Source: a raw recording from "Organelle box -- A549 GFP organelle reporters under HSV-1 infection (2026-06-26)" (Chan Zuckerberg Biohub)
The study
Live A549 human lung adenocarcinoma cells, each well carrying one GFP-tagged organelle marker, were left uninfected or infected with mCherry-tagged herpes simplex virus 1 (HSV-1) at MOI 3 and imaged every 3 h on a spinning-disk confocal.

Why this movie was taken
It is one field of an uninfected control well (A6), one of 9 control fields with this marker, for comparison with 32 infected fields (wells B6, C6). It was not chosen for what it shows and may be uneventful. Four panels of one field: top left, GFP-tagged CLTA (clathrin-coated vesicle marker), maximum projection that may not span the cells' whole depth; top right, label-free phase, one plane; bottom left, virus mCherry channel, one plane (no virus was added to this well); bottom right, Hoechst (DNA), one plane. Only 7 frames, at 0, 3, 6, 9, 12, 15 and 18 h after virus was added to the infected wells; 0.352 µm per pixel. Cells can move, divide or detach unseen between frames. Fluorescence is shown with fixed contrast and gamma 0.7; the brightest parts can saturate. Bleaching, drift and focus are uncorrected. Fields of one well may overlap and are not independent replicates.

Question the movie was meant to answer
Without virus, do the distribution and brightness of the clathrin reporter, the cells' shape and number, and their nuclei change over 18 h, and if so how?

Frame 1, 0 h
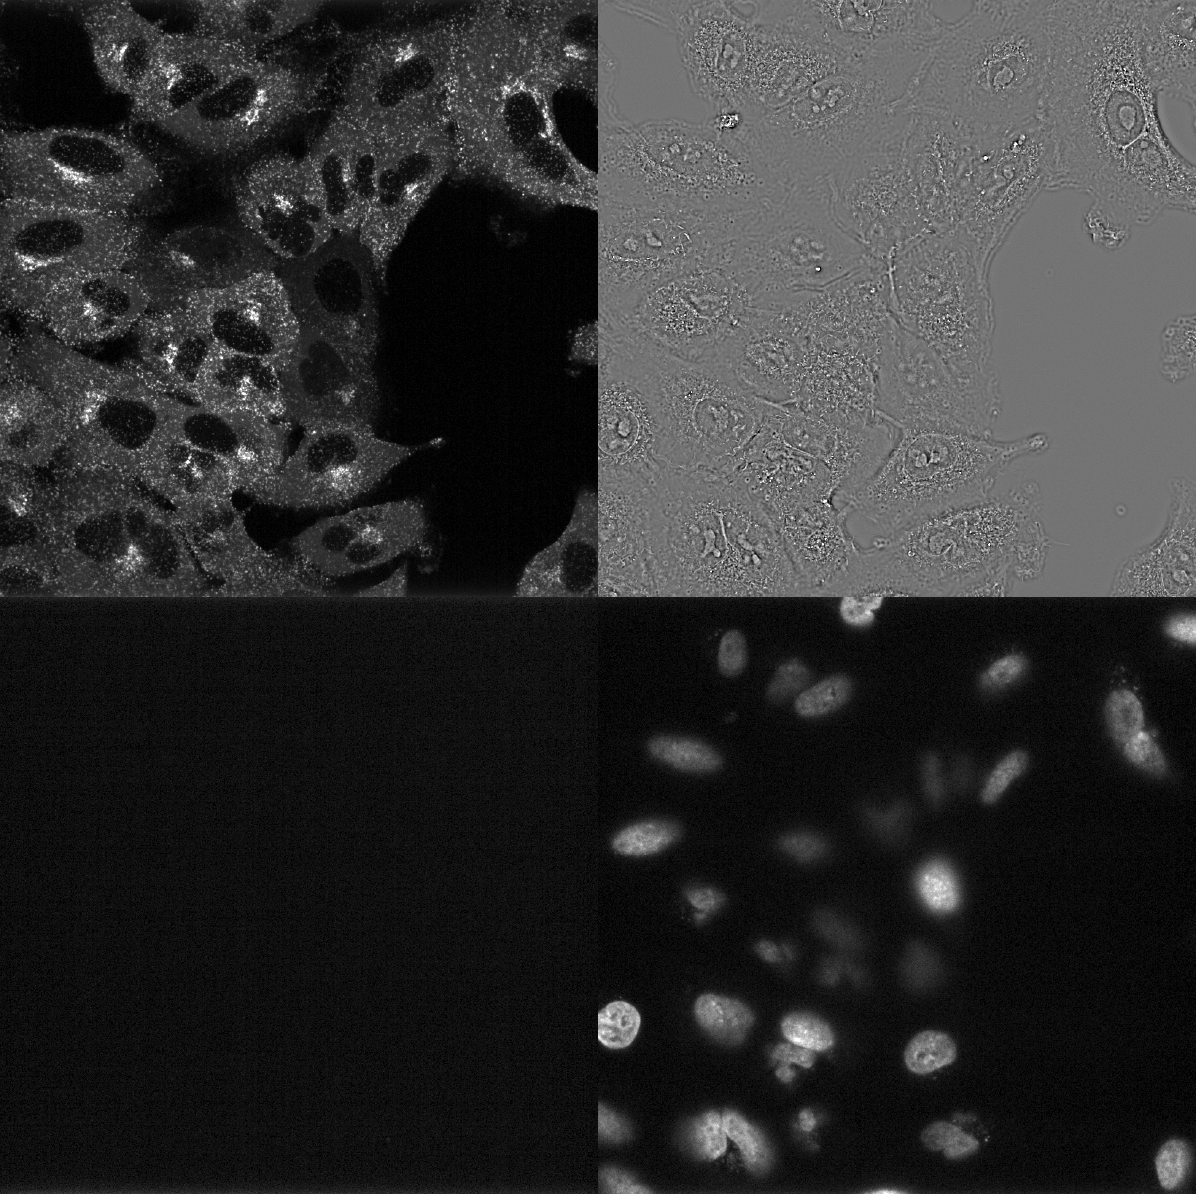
These A549 cells, epithelial-type cells from a human lung adenocarcinoma, run a constant membrane-recycling system, and GFP-CLTA marks the clathrin light chain that helps build its coats. From other work, clathrin assembles within seconds to minutes on the plasma membrane to internalise receptors, and on the trans-Golgi network and endosomes to sort cargo, then uncoats back into a cytosolic pool. Frames 3 h apart therefore report the steady-state balance of these pools, not single vesicles. The well asks what that balance, and the cells themselves, do without HSV-1.

At 0 h the cells look attached and well spread, forming a patchy sheet beside open substrate; one edge cell extends a tapered process into the gap. CLTA forms scattered puncta across each cell and a dense cluster against the nucleus, probably trans-Golgi and endosomal coats, over a diffuse cytosolic signal that leaves nuclei dark. A few cells are dimmer, probably expressing less reporter. The mCherry channel is empty, as expected.

Many nuclei are smooth ovals, but several are lobed, paired or fragmented, some with small Hoechst-positive bodies nearby that may be micronuclei. Such irregularity, suggesting earlier faulty divisions, exists here without virus. The faintest nuclei probably lie outside the single Hoechst plane, so their dimness does not indicate less DNA.

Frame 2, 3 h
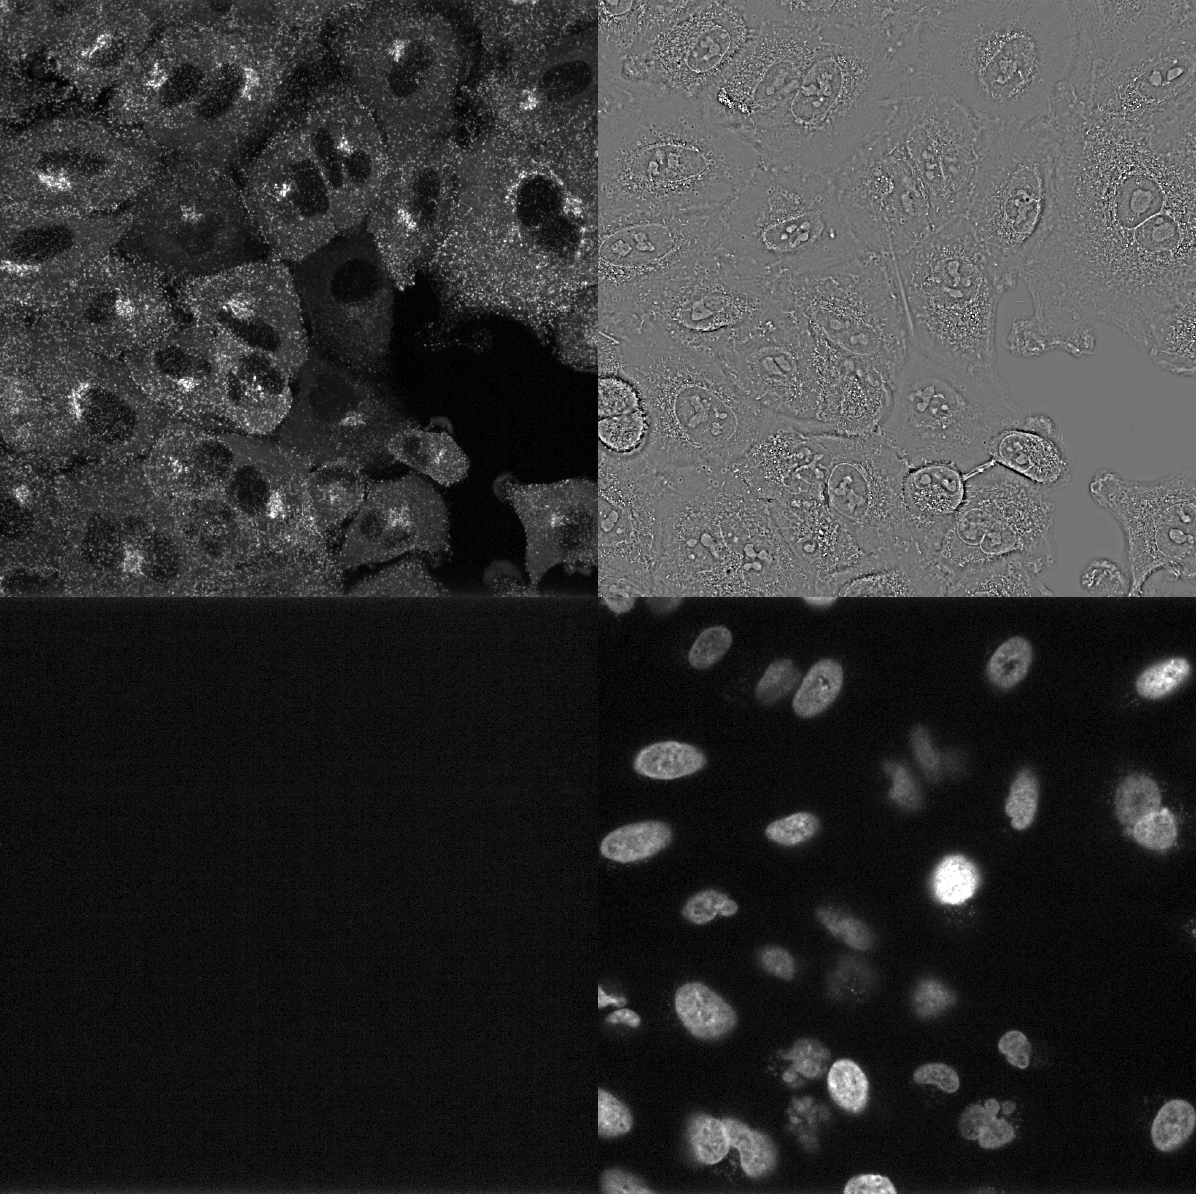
The uninfected cells keep proliferating and spread fast into open space. The edge cell that had a tapered process has evidently divided: two small, rounded cells now sit there, each with its own nucleus, joined by a thin intercellular bridge, so cytokinesis is nearly complete. At the opposite edge of the field, a tightly apposed rounded pair with two small nuclei is probably a second division. CLTA already forms a bright patch beside the nucleus in the outer bridged daughter, consistent with trans-Golgi coats reassembling after mitosis.

Neighbours have flattened into the gaps, and the large binucleate cell has pushed a broad, puncta-rich sheet into the clearing, probably by lamellipodial spreading. Judged by phase, bare substrate has shrunk by roughly 70% in these 3 h. Elsewhere CLTA keeps its nucleus-side clusters and scattered puncta, so the trafficking balance looks stable.

Several formerly faint nuclei are now sharper, supporting the out-of-plane explanation. One saturated nucleus still has nucleoli in phase, so its brightness alone does not indicate mitosis. Lobed and fragmented nuclei persist.

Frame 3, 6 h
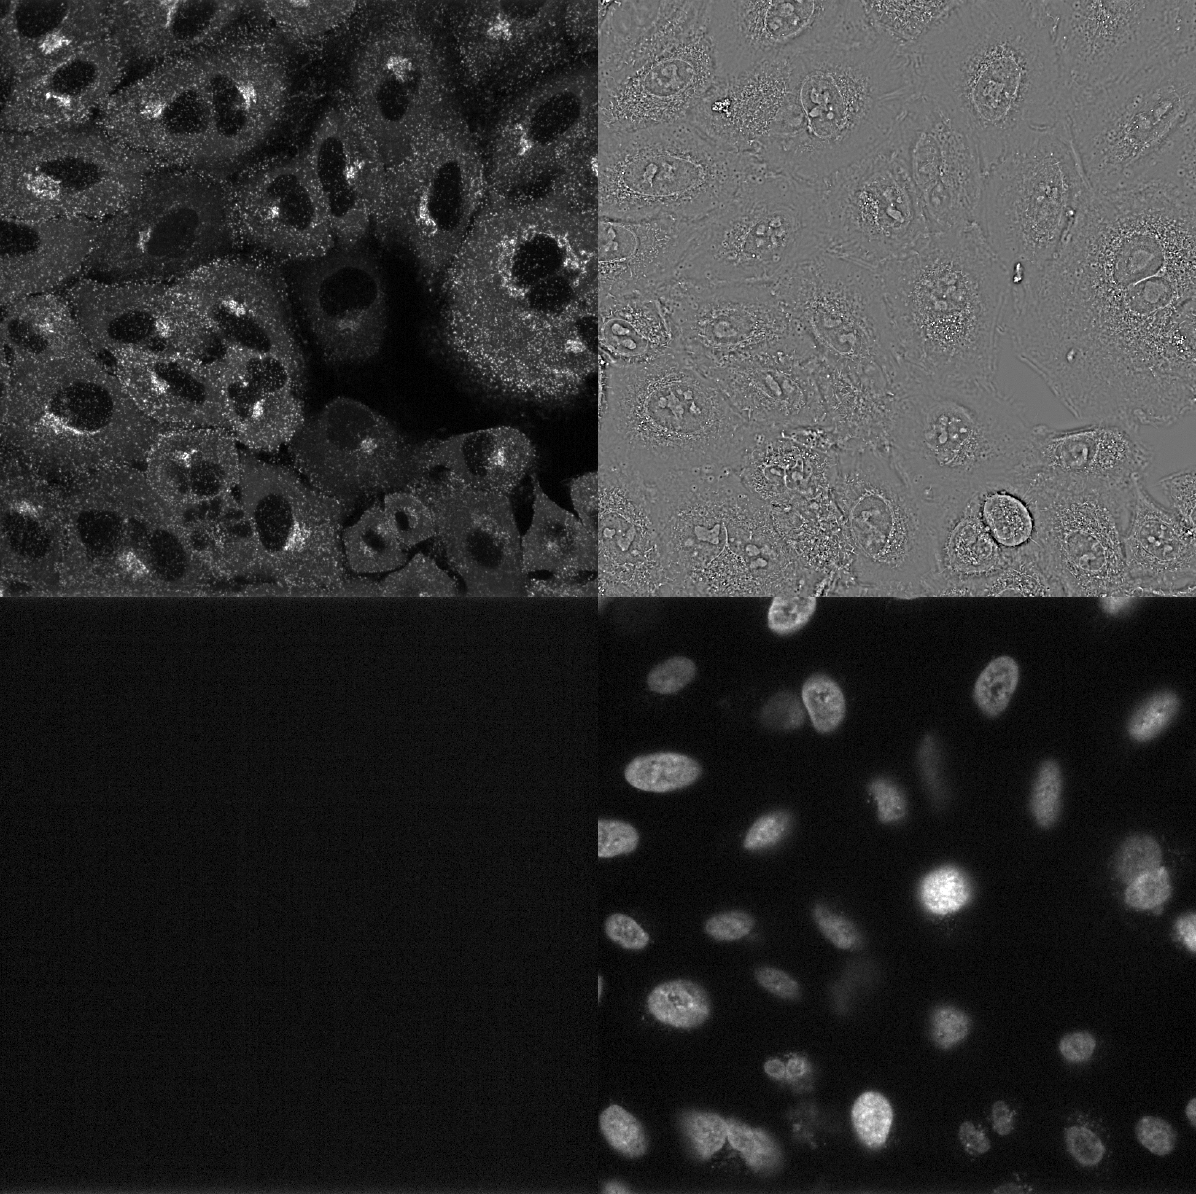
The uninfected sheet is still dividing and closing its gap. The probable dividing pair at the far edge is no longer rounded; a flatter cell with a smooth oval nucleus now lies there, supporting division and re-spreading. The bridge is gone from the other pair. The outer daughter has probably flattened along the gap, keeping its nucleus-side CLTA cluster. Nearby, the cell with the fragmented nucleus is no longer identifiable. In its place are two new small, compact cells with small nuclei and, beside them, a flatter cell with a larger nucleus; all three nuclei carry Hoechst-positive specks, as the fragmented one did. It may have divided, perhaps even into three, but movement between frames leaves these lineages uncertain.

The binucleate cell's front has advanced, leaving only a wedge of bare substrate. CLTA looks sparse at this margin where phase shows thin lamella, so the CLTA-dark zone overstates the gap.

CLTA clusters persist, but puncta over nuclei are fewer, perhaps because the projection captures less surface membrane; this is not evidence of reduced endocytosis. The brightest nucleus remains round and undivided, so it shows no progression through mitosis.

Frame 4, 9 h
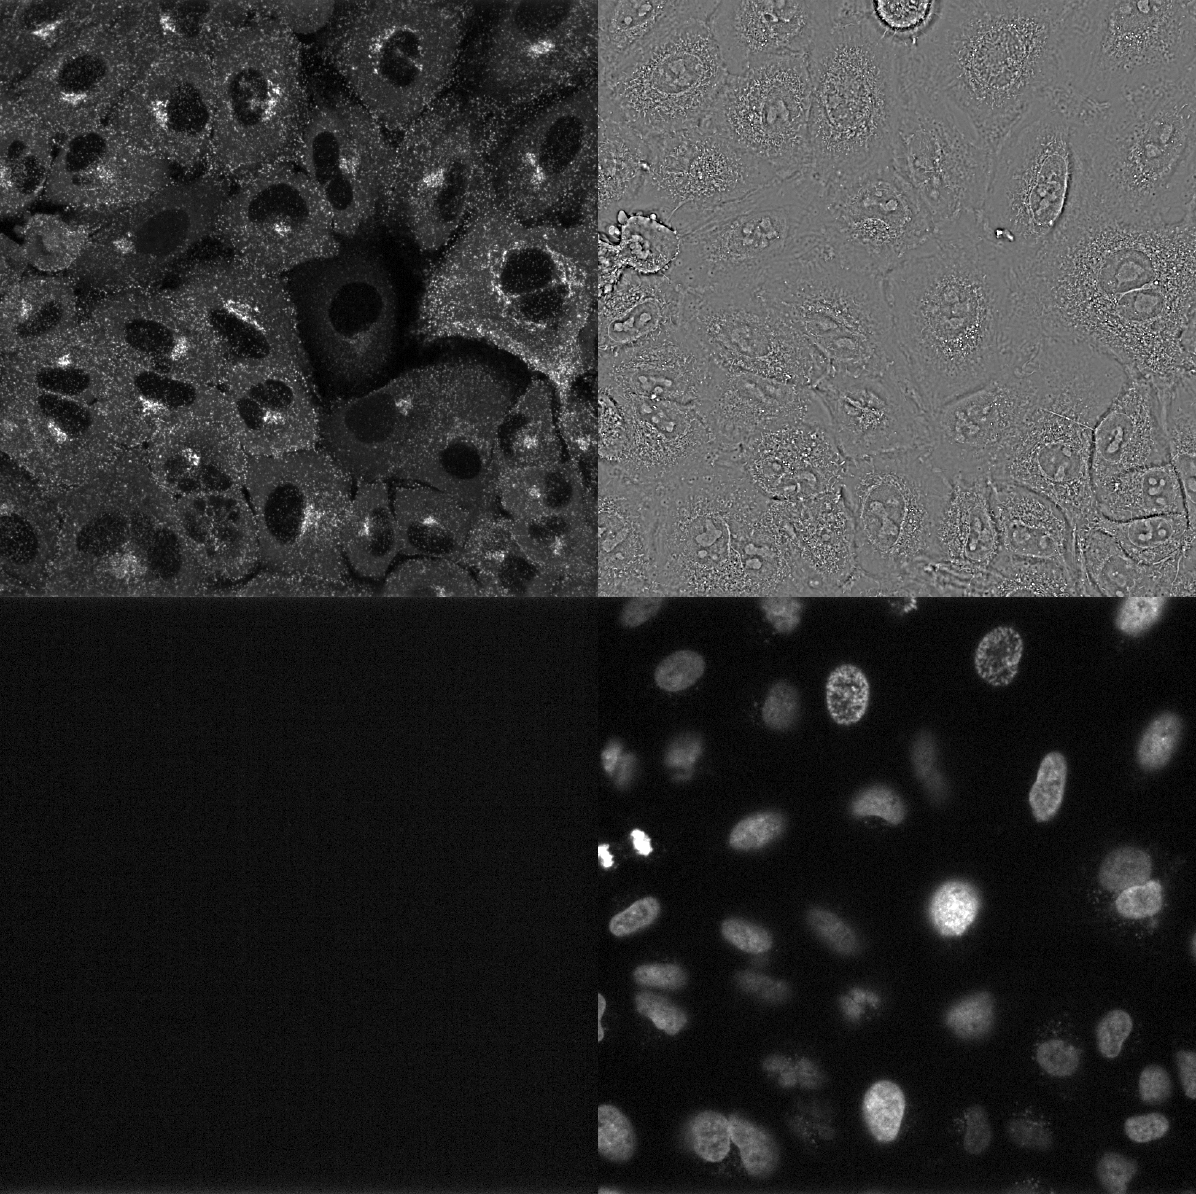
The uninfected sheet is in a burst of division. Two nuclei now have coarse, thread-like chromatin inside a smooth outline and no clear nucleoli in phase, as in prophase, and CLTA has loosened from compact one-sided clusters into arcs and spots around and over them, consistent with the Golgi coming apart before mitosis. A rounded cell at the top edge has condensed chromosomes and mostly diffuse CLTA. At the left edge, two compact, saturated Hoechst masses about 13 µm apart lie in a rounded, irregular cell body that reaches the field edge, one mass inside its rounded part. It is probably in late anaphase or telophase, though the blebbing leaves cell death possible.

Two large oval nuclei have apparently each been replaced by a smaller pair, so mitosis and re-spreading can fit within 3 h. The small compact cells seen at 6 h have probably flattened and moved apart, with clear CLTA clusters, supporting recent division.

Phase no longer shows bare substrate in the gap: the binucleate cell has drawn its CLTA-rich front back, but the weakly labelled cells below have spread in, and the dark zone that remains appears to be thin lamella. Interphase cells keep their usual CLTA pattern. The brightest nucleus remains undivided.

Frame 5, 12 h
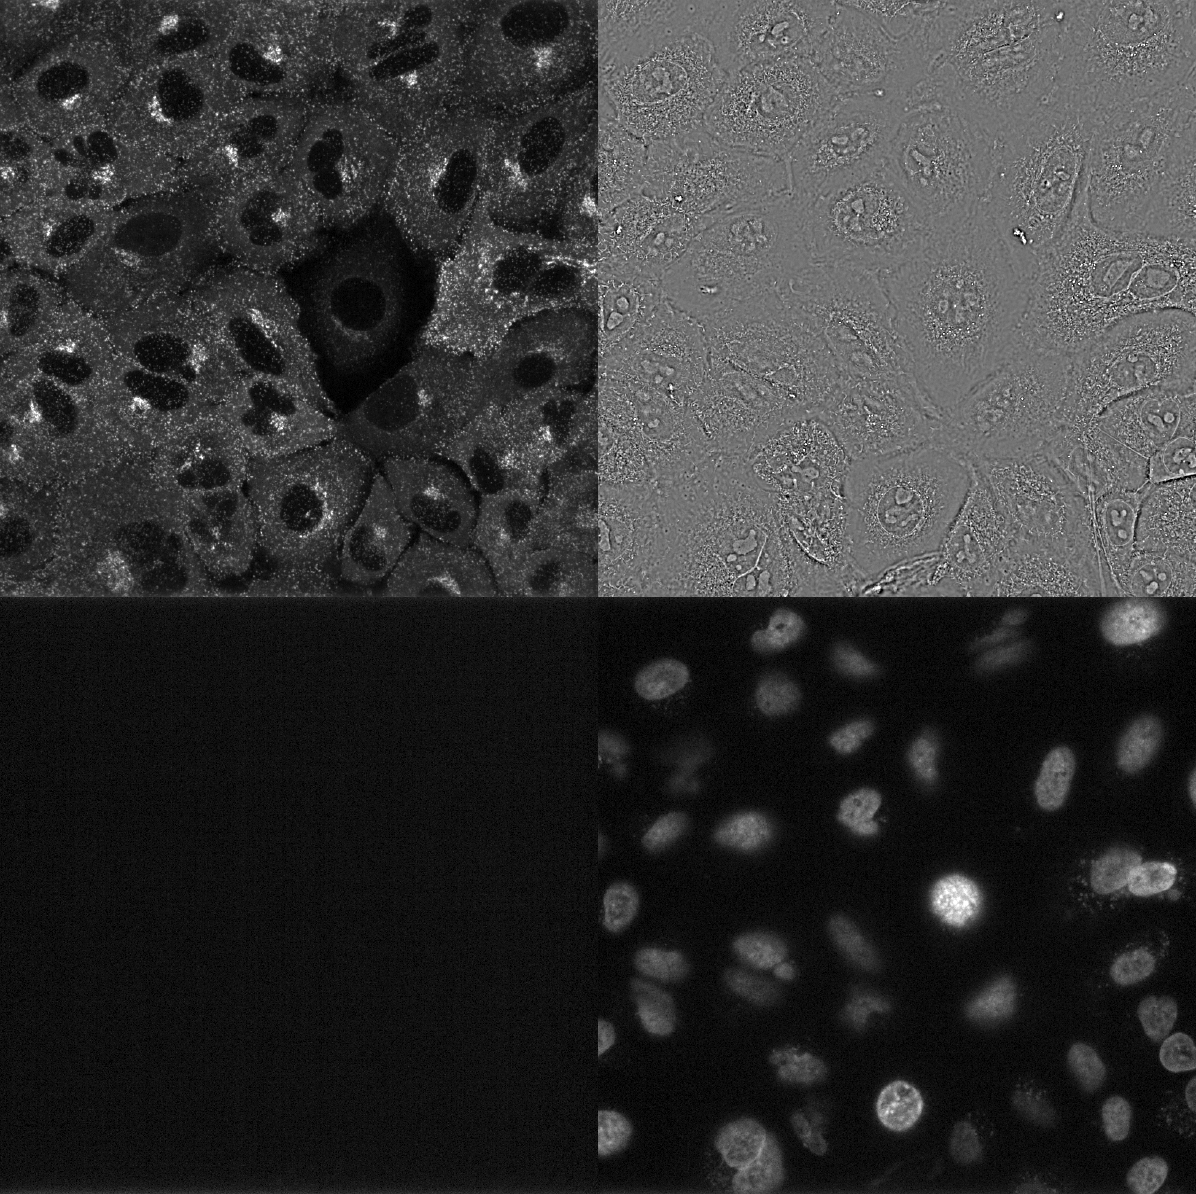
The divisions under way at 9 h have mostly finished. One prophase cell has been replaced by two separated smaller nuclei, each with its own CLTA cluster, consistent with Golgi-associated coats regathering once the daughters leave mitosis. The other prophase nucleus has given way to several narrow, parallel nuclear profiles with separate CLTA clusters. It probably divided too, but poor focus leaves it unclear whether these nuclei are fragmented or cytokinesis was complete. At the left edge, a small oval nucleus in a flattened cell now favours telophase over death for the blebbing cell.

A nucleus near the bottom has rounded and gained a sharp, clumpy rim while CLTA partly encircles it, so that cell may be approaching prophase.

The CLTA-rich binucleate cell has pulled back further and looks brighter, perhaps because it is thicker. Phase shows no clear bare patch around the weakly labelled cell holding the brightest, still undivided nucleus, so the remaining CLTA-dark zone is probably mostly its thin lamella. Elsewhere the interphase CLTA pattern is unchanged.

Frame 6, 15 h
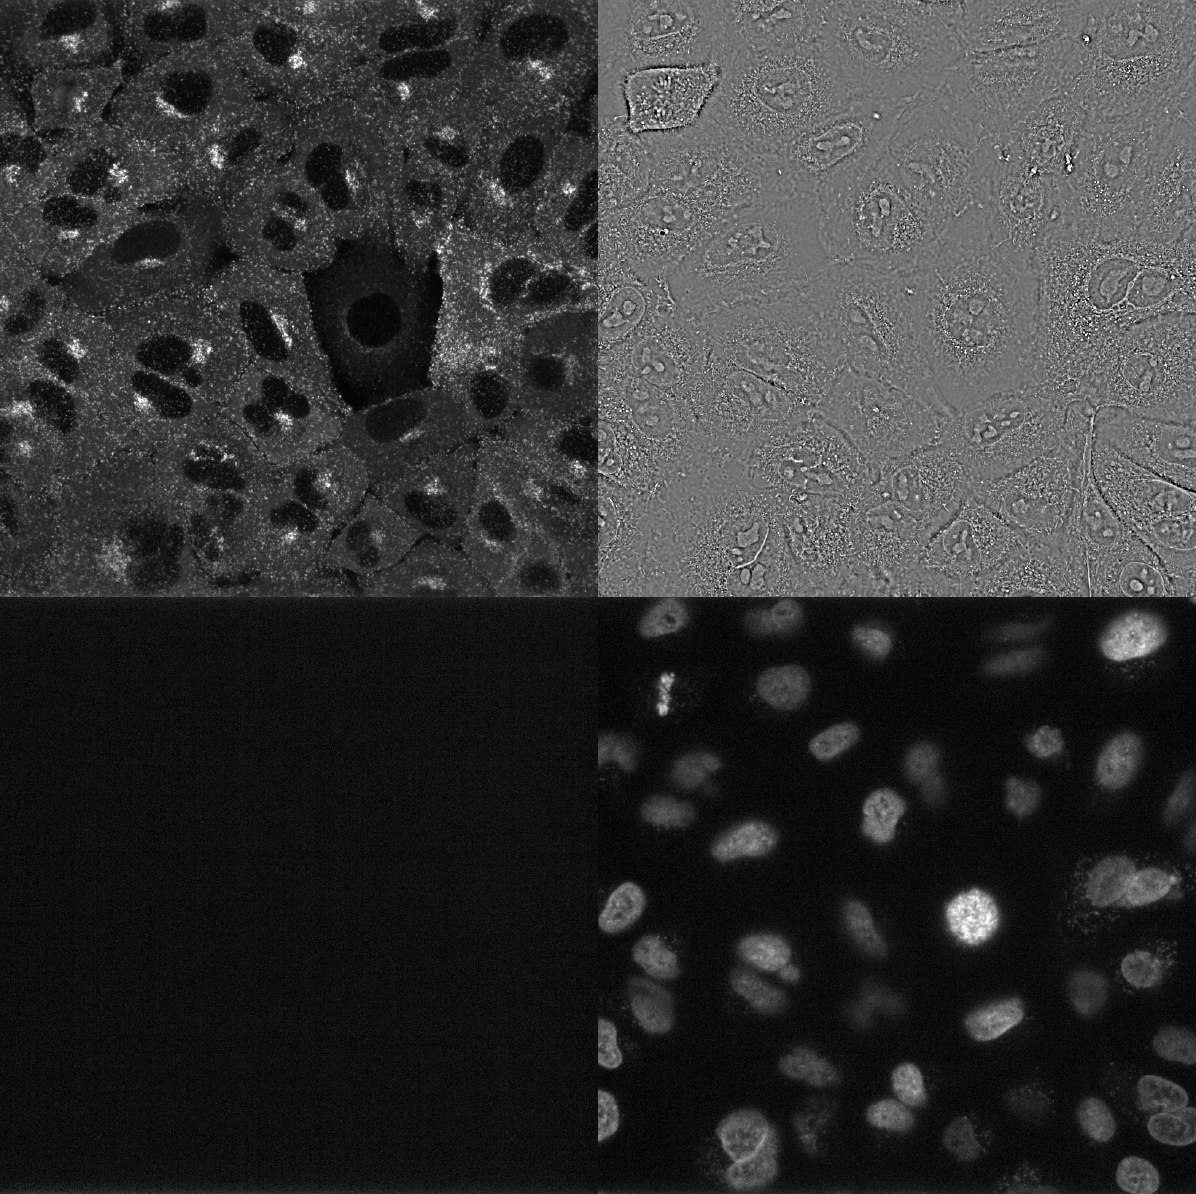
The uninfected sheet keeps producing daughters. The cell that looked close to prophase near the bottom has been replaced by two small, adjacent nuclei, each with its own CLTA cluster, which supports that reading. An elongated interphase nucleus above the binucleate cell has also given way to two small ones with separate clusters, so mitosis and reassembly of the nucleus-side coats probably fitted within 3 h. Near the upper left, a contracted, refractile cell holds a side-on metaphase plate. Its CLTA is mostly diffuse, as expected when the Golgi is dispersed, with one compact cluster about 5 µm to the side of the plate. That cluster could be residual Golgi or endosomal coats, or clathrin at the spindle, where it is found in other cells (PMC2518958). The cell's predecessor is uncertain because another nucleus now lies just above.

The parallel nuclear profiles at the top now resolve into two elongated nuclei, favouring a two-daughter division over fragmentation.

The binucleate cell has re-spread about 14 µm along the CLTA-dark neighbour, yet its reporter is about as bright as at 12 h, so thickness alone may not explain its brightness. The brightest nucleus remains undivided, and interphase CLTA is otherwise unchanged.

